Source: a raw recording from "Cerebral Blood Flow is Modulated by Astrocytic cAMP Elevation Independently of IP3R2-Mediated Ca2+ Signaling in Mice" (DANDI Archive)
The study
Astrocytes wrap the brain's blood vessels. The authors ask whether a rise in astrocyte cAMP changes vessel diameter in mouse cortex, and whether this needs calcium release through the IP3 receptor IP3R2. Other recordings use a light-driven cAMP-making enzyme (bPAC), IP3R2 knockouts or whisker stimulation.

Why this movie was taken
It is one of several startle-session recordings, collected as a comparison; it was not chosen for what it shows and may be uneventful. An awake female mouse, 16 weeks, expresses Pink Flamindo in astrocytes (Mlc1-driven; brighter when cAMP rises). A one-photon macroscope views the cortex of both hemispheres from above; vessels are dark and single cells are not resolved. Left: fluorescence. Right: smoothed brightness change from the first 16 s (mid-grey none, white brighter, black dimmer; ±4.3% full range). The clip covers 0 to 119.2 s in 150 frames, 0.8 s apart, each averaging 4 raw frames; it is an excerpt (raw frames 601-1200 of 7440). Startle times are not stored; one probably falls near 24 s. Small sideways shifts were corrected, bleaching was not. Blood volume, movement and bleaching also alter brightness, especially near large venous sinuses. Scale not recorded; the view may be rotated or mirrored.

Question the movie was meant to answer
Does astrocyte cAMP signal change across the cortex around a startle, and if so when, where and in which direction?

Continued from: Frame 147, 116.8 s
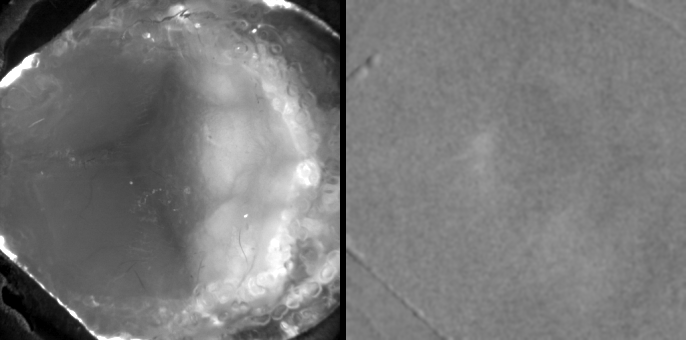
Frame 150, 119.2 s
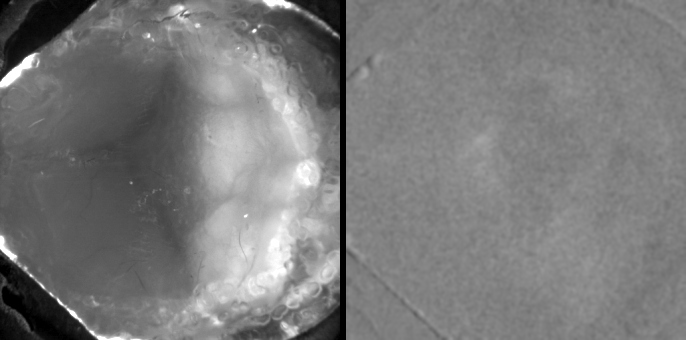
The astrocytes end the clip close to their starting signal, and nothing distinct happens in these last seconds. The bright lobes and cortex recover slightly from their dip, to 0-0.4% and about 0.1% above their start, within the swings seen before the startle or close to them. The confluence keeps its small patch of about 0.7%, slightly softer by 119.2 s and without the streak toward the midline limb.

About 95 s after the probable startle, the clearest response was therefore fast, repeated brightening along the dural sinuses, probably less absorbing blood combined with brain movement. The candidate for cAMP is the slow rise that began near 30 s, reached about 1.4% in the bright lobes and about 0.4% in cortex away from the veins, held until about 65 s, and had halved in both by about 91 s. Its delay and persistence suit cAMP, but its fluctuations were shared with the sinuses, so lower capillary blood volume could explain it equally well. Blood and bleaching were not corrected, and the startle time is not recorded, so neither the size nor the source of an astrocyte response is settled.

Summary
Astrocytes tile the brain, and in other work noradrenaline released by arousal can raise their cAMP through β receptors. Pink Flamindo reports that rise, but overlying blood absorbs its light, so each point mixes astrocytes with vessels.

Before the startle the whole brain signal swung slowly by a few tenths of a percent, most along the forked venous sinuses, which dimmed by up to 0.9% at 16.0-18.4 s and partly recovered by 22.4 s, probably through spontaneous filling. At 23.2 s they brightened abruptly, saturating the map at their confluence. The brightening spread until 24.8 s, receded, returned at 28.0 s, and rebuilt more gradually to 32.0-32.8 s, now including thin branches. Less absorbing blood plus brain movement probably explains this. From about 30 s, tissue brightened slowly and diffusely: lobes beyond the fork, perhaps cerebellum or midbrain, by about 1.4% from 40 s, and cortex away from the veins by about 0.4%. Both held until about 65 s, halved by about 91 s and were nearly gone by 119.2 s. Either slowly cleared cAMP or lower capillary blood volume could produce this.

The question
The movie answers only partly. The signal does change around the probable startle, upward, in two ways. The fast change, at 23.2-24.8 s and 28.0 s, lies mainly along the sinuses; its speed and vessel-shaped course point away from astrocyte cAMP, and the accompanying tissue brightening had mostly vanished by 26.4 s.

The slow change is the cAMP candidate. It is strongest in the lobes, small but sustained in cortex, absent outside the brain, and still growing while the sinuses dim. Yet tissue and sinuses share its fluctuations, as they did before the startle. In other work, a startling air puff produced no significant astrocyte cAMP rise in auditory cortex (PMC6981284). This recording cannot separate cAMP from blood. Four other startle recordings jolt at the same moment, which supports the timing, and brighten slowly in similar lobes by about 0.8-1.6%, with less in cortex.

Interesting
1. The sinuses brightened in two abrupt bouts (23.2 and 28.0 s), then in a slower phase that included tributaries (32.0 s). Bracing might compress veins first, with constriction following; large draining veins also lose haemoglobin early when mice start to run (PMC11931294). I am fairly confident of the sequence, less so of the mechanism. Muscle recordings, reflectance imaging of haemoglobin and adrenergic blockers could separate them.

2. The lobes brightened about three times as much as cortex, with a similar time course. Their astrocytes might respond more, or simply express more sensor over different vessels. I am confident of the change, not of a cAMP origin. A cAMP-insensitive sensor, haemodynamic correction, β-receptor blockade and histology would test it.

3. The whole brain brightened and then dimmed before the probable startle (6-22 s). This could mark a spontaneous change in arousal, breathing or vessel tone that alters the starting state. I am fairly sure of the swing, unsure of its cause. Pupil, breathing and body-movement recordings across startle and no-startle trials could identify it.

